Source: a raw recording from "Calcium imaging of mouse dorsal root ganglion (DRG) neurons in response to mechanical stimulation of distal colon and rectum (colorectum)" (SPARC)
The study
The authors harvest mouse colorectum with spinal nerves and dorsal root ganglia (DRGs) attached, stimulate the colorectum mechanically and chemically, and image which DRG neurons respond and where they lie.

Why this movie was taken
It is one of many recordings, not chosen for what it shows, and may be uneventful. It films the live ex vivo T13 ganglion of mouse 20200917 (saline group) during graded colorectal distension (steps from 15 to 60 mmHg, read from the file name). VGLUT2 sensory neurons express GCaMP6f (brighter when calcium rises); widefield. Left: fluorescence as deposited, reduced in size. Right: same field, aligned, each spot's rise over its baseline relative to its surroundings (black none, white 6%), lightly smoothed; it hides changes shared by the whole field, and focus shifts, movement or debris can light it up. Rings or crescents there during tissue shifts are probably dust. 175 frames, one in 7 of 1225 kept, so brief events can be missed. No time stamps (complete recordings of this series last about 30 to 35 s); stimulus times and scale are not recorded. Only a small share of a ganglion's neurons serve the colon.

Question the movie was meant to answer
Do any neurons in this ganglion change their calcium signal during colorectal distension, and if so which, where and when?

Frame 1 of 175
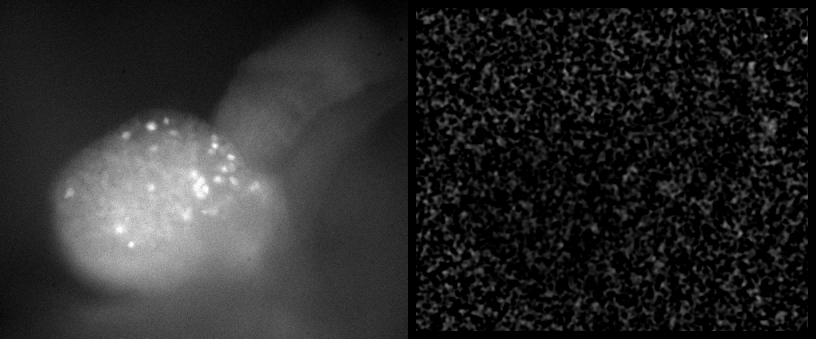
The T13 dorsal root ganglion houses the cell bodies of sensory neurons, each sending one axon branch out to the body and another into the spinal cord. From other work, T13 lies in the thoracolumbar group of ganglia that reach the colon through the lumbar splanchnic nerve. Stretching the gut wall opens mechanically gated channels in the afferent endings, and the resulting spikes travel up the axon. If they invade the soma, voltage-gated calcium channels open and GCaMP6f brightens quickly, then fades over roughly a second as calcium is cleared. Stepped distension asks which somata receive such spikes, and whether any need higher pressure; most should stay silent because they serve skin, muscle or other viscera.

At this moment the ganglion appears to be at baseline. A rounded body packed with dimly fluorescent neurons joins a paler nerve or root trunk, and about two dozen somata stand out, many grouped near that junction. None has a matching spot in the rise-over-baseline map, which holds only fine noise, so their brightness is a standing one: probably strong GCaMP expression, a superficial position, or high resting calcium, perhaps from injury during dissection. Brightness alone therefore does not mark them as colonic afferents.

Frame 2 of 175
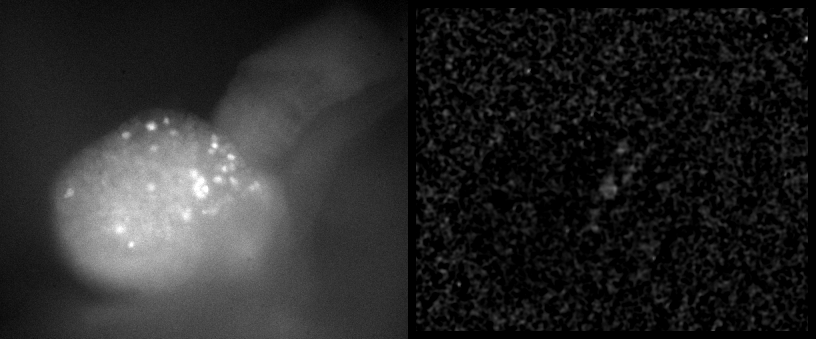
The ganglion is probably moving slightly rather than signalling. In the rise-over-baseline map, a faint patch now lies over the brightest cluster beside the nerve junction, with smaller ones over neighbouring bright cells toward the trunk. All are well below the 6% ceiling, and no single cell stands out in the raw fluorescence, while the ganglion as a whole brightens by about 0.3%.

Spikes arriving in several colonic afferents together could also raise a group of somata, since stretch recruits many endings at once. However, the patches cover closely packed, already bright cells as one diffuse area, where a slight tilt or focus shift would raise the signal, and the isolated bright somata elsewhere show no matching rise. A local tilt fits this better than spikes in particular cells. A true transient should keep climbing in individual rounded somata and then decay. The rest of the ganglion stays at baseline.

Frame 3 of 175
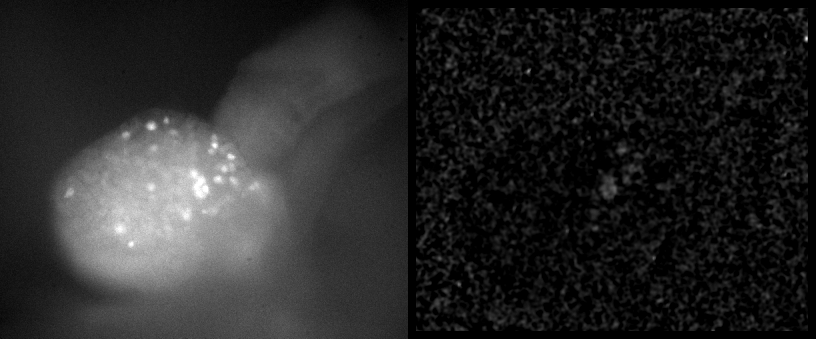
The neurons beside the nerve junction have not gone on to a clear calcium transient. The faint patch over the brightest cluster persists at about the same level, still far below the 6% ceiling. The weaker signals over neighbouring cells toward the trunk remain but barely exceed the noise, and the raw fluorescence of these somata looks unchanged.

If the recording lasts 30 to 35 s, about 0.2 s has passed. GCaMP6f rises within that time when a burst of spikes invades the soma, so a strongly driven colonic afferent should probably have brightened further by now. The plateau weakens the idea of a synchronous distension response and fits better with a small lasting tilt or focus offset across these crowded, bright cells. A low, steady firing rate could also hold calcium slightly raised, so weak activity is not excluded. No other neuron in the ganglion shows a distinct rise.

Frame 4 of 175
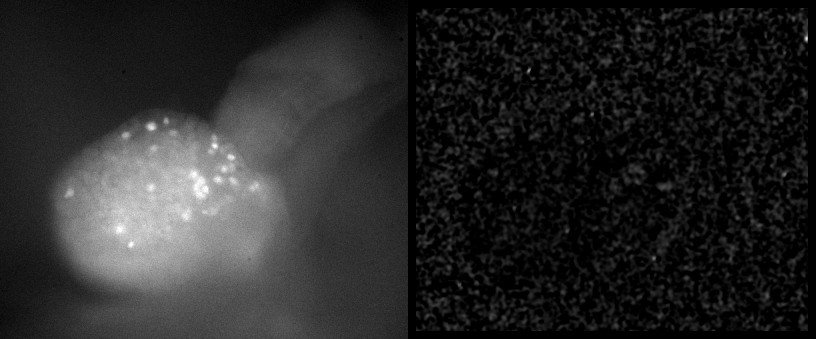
The neurons in the brightest cluster beside the nerve junction have returned to baseline. Their faint patch in the rise map has sunk into the noise within one sampled interval, about 0.2 s if the recording lasts 30 to 35 s. The offset suggested in the last note was therefore not lasting.

A large sensory soma usually clears a calcium load more slowly than this, so so quick and shared a loss looks more like a small tissue movement than the end of a spike-driven transient, though a very small calcium signal near the noise could also vanish this fast. Weak signals remain over the neighbouring cells toward the trunk and over the soma at the junction itself, and a vague band appears along the ganglion's margin below it. A margin brightening together with bright cells would suit slight tilt or displacement, perhaps from pulling on the attached nerve. No neuron yet shows a convincing distension response.

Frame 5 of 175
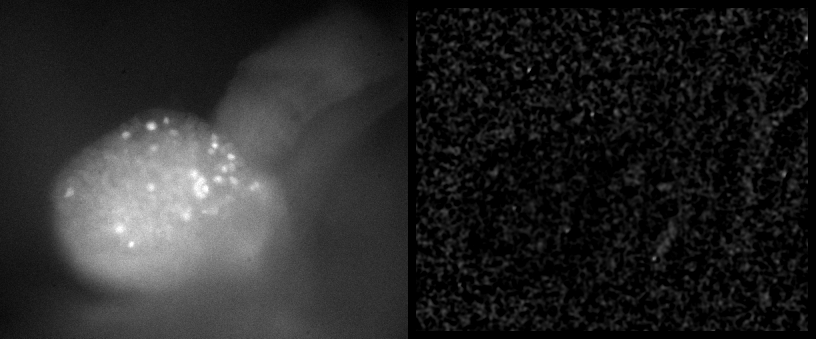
The ganglion is probably shifting slightly rather than signalling. The band along its margin below the nerve junction has become more distinct while no soma has gained calcium. The band is a continuous strip several cell diameters long that follows the tissue edge, whereas a firing sensory neuron should light up as a rounded body. A fainter streak now also appears near the border of the attached trunk, although it barely rises above the noise. Edges of ganglion and nerve brightening together would fit a small pull or tilt, perhaps passed along the nerve as the colorectum is handled or inflated, but the stimulus time is unknown.

The soma at the junction keeps its weak signal without climbing, and the neighbouring cells toward the trunk have faded slightly. Neither follows the course of a spike-driven transient. This strengthens the movement reading from the last note, and no distension-responsive neuron can be identified yet.

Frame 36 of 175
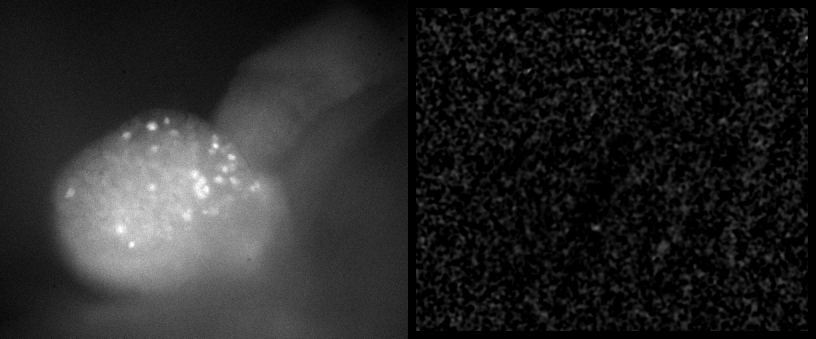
One sensory neuron has fired a long bout since the last note, and its calcium is now almost back at baseline. It lies in the body of the ganglion, on the side away from the nerve, and is inconspicuous in the raw fluorescence. A small transient came near frame 10, then calcium climbed from frame 15 and stayed high, with several crests, to about frame 31 (roughly 3 s, assuming a 30 to 35 s recording). Repeated spikes keeping somatic calcium channels active would hold it there. The fall then took about 1 s, the pace at which calcium is cleared and GCaMP6f dims.

The whole ganglion also shifted toward the trunk side by about a quarter of a soma's width near frame 8 and returned near frame 32. That lasts 4 to 5 s, close to the 5 s pressure steps used in a related preparation (PMC6513768), so inflating gut may have pulled on the nerve. The neuron's small first transient follows the shift within about 0.4 s, and its bout ends with it, which would suit a distension-sensitive afferent. One pairing could still be coincidence, and pressure itself is not shown.

A second soma, beside an isolated bright cell on the nerve-facing half, rose weakly near frames 8 and 36. The cluster and margin keep alternating as the tissue rocks.

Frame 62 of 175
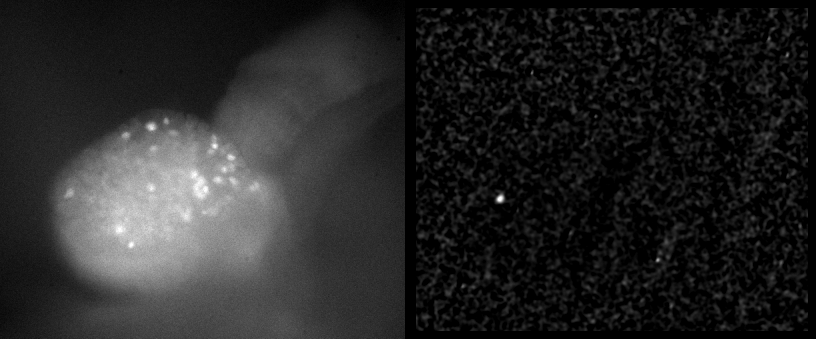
The same sensory neuron, on the side of the ganglion away from the nerve, is firing again. Its calcium rose abruptly at frames 38 to 39 and stayed high to about frame 56, some 3 to 3.5 s (assuming a 30 to 35 s recording), brighter than in its first bout. It then sank to a low level near frame 58 and jumped up again about 0.4 s ago. The long plateau fits sustained spiking and the late jump a further burst. The cell is inconspicuous in the raw fluorescence, so resting brightness does not predict activity.

The ganglion has been pulled toward the trunk side a second time, slightly further than before, since about frame 40. The neuron rose within one or two sampled intervals of that shift, as in the first pairing. A repeat makes chance less likely and favours an afferent driven by pressure steps that also tug the nerve, although direct traction on the axon could act alike. The dip while the shift is maintained suggests adaptation or bursting.

The cluster and margin still brighten in alternation about every 0.8 s. This rocking is separate from the slow shifts and perhaps comes from perfusion; the active soma does not follow it, and no other neuron has joined the bout.

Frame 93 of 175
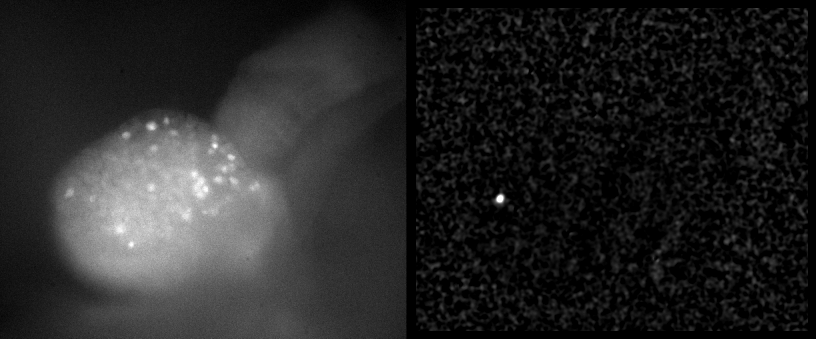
The same sensory neuron, on the side of the ganglion away from the nerve, is firing again after falling silent. As the ganglion slid back near frame 65, its calcium ran down and reached baseline by frame 70. A third shift toward the trunk side began near frame 73. Within one or two sampled intervals the soma gave a short transient, and from frame 79 its calcium has stayed high, with crests about 0.7 to 1 s apart, for some 2.5 s (assuming a 30 to 35 s recording).

Three returns in step with three shifts support a distension-driven afferent: stretch probably opens channels in its endings, and release lets it rest. The full recovery between bouts argues against calcium overload in an injured cell. Spontaneous bursting would have to match the shifts by chance.

A second neuron also fired, beside an isolated bright soma on the nerve-facing half. Its compact spot rose from frame 66, peaked at about half the display ceiling at frame 69, and faded over roughly 1 s. That peak fell between shifts, so it does not look driven by distension and may be spontaneous. The cluster and margin continue their weak alternation.

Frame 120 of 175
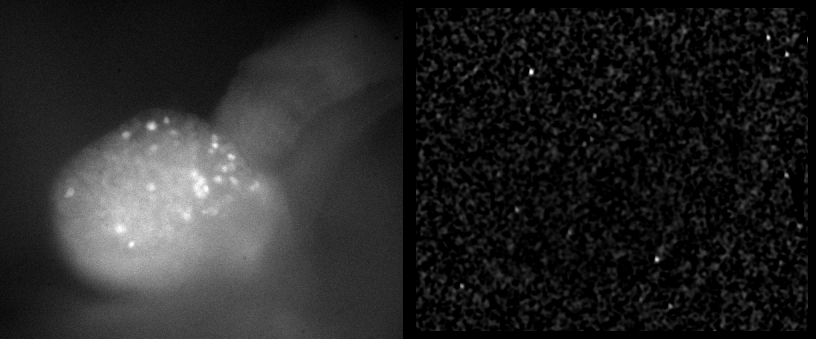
The active sensory neuron, on the side of the ganglion away from the nerve, is returning to baseline after one last burst. Its calcium dipped near frame 97, as the ganglion slid back from the third shift, then peaked once more at frames 99 to 100 and drained to the noise over about 2 s (assuming a 30 to 35 s recording). That last peak just after the return may be a response to release, or a final burst unrelated to it.

The largest shift of the ganglion, more than half a soma's width toward the trunk side, began near frame 105 and still holds. The neuron did not rise with it. It gave only a short transient near frame 114, about 1.5 s later, which faded over roughly 1 s. A larger pull with less firing shows that the soma's signal is not a movement effect. If this shift marks another pressure step, the ending has probably adapted or become fatigued; in other work splanchnic muscular afferents adapt faster than pelvic ones (PMC6288476).

The sharp new points are not neurons: they are smaller than somata, hold steady, and also lie outside the ganglion. They are probably dust fixed on the optics, exposed because the tissue has moved under it. No other soma shows a convincing rise.

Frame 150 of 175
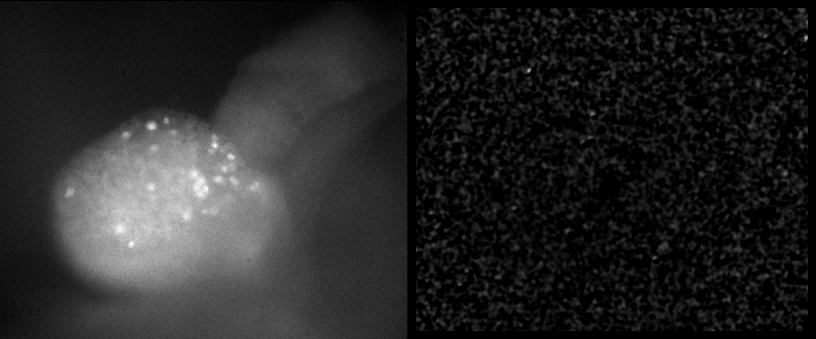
The sensory neuron that fired earlier, on the side of the ganglion away from the nerve, is silent and has been since its last short transient about 5 to 6 s ago (assuming a 30 to 35 s recording). No soma-sized rise returned over it, either in the last part of the largest shift or after it ended, although a brief burst between samples could be missed. Staying at baseline after recovery further weakens the injury reading and fits an afferent whose stimulus has ended or to which it has adapted.

The ganglion slid most of the way back near frame 130, and the dust-like points faded with it. This closes a fourth shift of about 4 to 5 s, with pauses of about 1.5 s between them, which matches four pressure steps better than slow relaxation of the preparation. The pressures themselves are not shown. The neuron was active through most of the first three shifts and nearly silent in the fourth.

No other neuron shows a convincing rise. The bright cluster alternately dips below its surroundings and recovers, as expected if the tissue is still rocking.

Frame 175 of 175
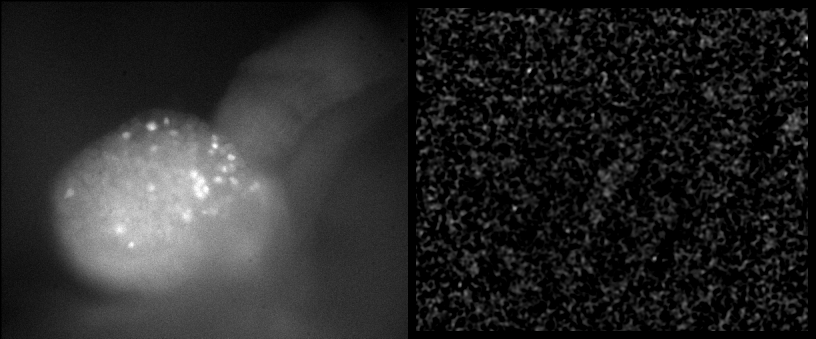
The ganglion ends the recording at rest. The sensory neuron on the side away from the nerve shows no renewed calcium rise, and no other soma gains a compact signal. The cluster by the junction keeps its weak rocking alternation, and in the last sampled interval a faint, diffuse patch lies over it. Another appears beside the nerve, outside the ganglion, while noise strengthens across the whole field. That points to continuing rocking and a noisier final sample, not to spikes.

Across the recording, this one neuron gave the only strong response. It fired in repeated bouts from about frame 10, with long plateaus during the first three sideways shifts of the ganglion and only a short transient in the fourth, and was silent from about frame 121. If the shifts mark the pressure steps, it is a distension-sensitive afferent that responded early and then adapted or failed. A second neuron on the nerve-facing half gave weaker transients, clearest near frame 69, that did not follow the shifts. The otherwise quiet ganglion would fit sparse colonic innervation, though brief or weak responses could have been missed.

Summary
A sensory neuron's soma shows calcium rises when spikes from its peripheral ending invade it and open calcium channels; pumps and exchangers then clear the load. One neuron in this T13 ganglion, on the side away from the nerve, did this strongly and repeatedly. Times assume a 30 to 35 s recording.

After a small transient near frame 10 (about 2 s), its calcium was high over frames 15–33 and 38–57. Shorter rises followed at 59–66 and 74–77, then a long, subdivided bout at 79–103 and a last short one at 113–119 (19–24 s). It then stayed silent to the end. All bouts share one position, so they come from one cell. A second neuron, beside an isolated bright soma on the nerve-facing half, gave weaker transients near frames 8, 37 and 69.

The whole ganglion also shifted toward the trunk side four times, at about frames 8–32, 40–65, 73–97 and 105–130, each for 4 to 5 s. The bright cluster's weak changes come from a separate, faster rocking.

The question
Largely answered, by inference. One neuron clearly changed its calcium signal. The four shifts match the four 5 s steps (15, 30, 45 and 60 mmHg) used in a related preparation (PMC6513768), so they probably mark the distensions as the gut pulls on the nerve. The neuron rose within about 0.4 s of the first three onsets, and 61 of the 69 frames in which its signal was high lie inside the shifts.

A second recording of the same ganglion, focused differently, repeats both: the four shifts fall at the same frames, and the same neuron fires mainly in the first two, briefly in the third and never in the fourth. Spontaneous firing is therefore unlikely, though traction on the axon or mesentery could contribute. It was quiet before the first shift and after the last. The second neuron fired at different times in the two recordings, so its link to distension is unsupported.

Pressures were not recorded. If they ascended in the usual order, the neuron responded from the lowest step, as a low-threshold afferent would. The clipped display hides any grading, and weak or brief responses may have been missed.

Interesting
1. The neuron responds best to the first three shifts and barely to the fourth, where the ganglion moves most. The pattern is clear and rules out movement as the source of its signal; the cause is a guess. Its ending may adapt: in other work splanchnic muscular afferents adapt faster than pelvic ones (PMC6288476). Fatigue or conduction failure are alternatives. Single steps in random order with long rests, and pressure recorded alongside, would separate threshold from adaptation.

2. The active neuron is inconspicuous at rest, while the brightest somata stay silent. Bright cells may express more GCaMP, hold high calcium after injury, or serve other targets. The contrast is clear here, but one strongly active cell proves no rule. Retrograde tracing from the colon, a viability dye and nerve stimulation would test this.

3. Bouts are subdivided, with crests often under a second apart and short pauses even while a shift is maintained. Intrinsic bursting, fluctuating pressure or gut contractions could do this. Contractions are less likely if, as in the related preparation, the bath contained nifedipine (PMC6513768), but this file does not say. Recording pressure and diameter would help.

4. Activity in this soma does not visibly spread to its neighbours and clears over about 1 to 2 s. In other work, colonic inflammation increases gap-junction coupling between the satellite glia of different DRG neurons (PMC4602093), so isolation would fit weak coupling in this saline animal. Confidence is low, because weak spread would be hidden. Comparing inflamed ganglia, with and without gap-junction blockers, would test it.

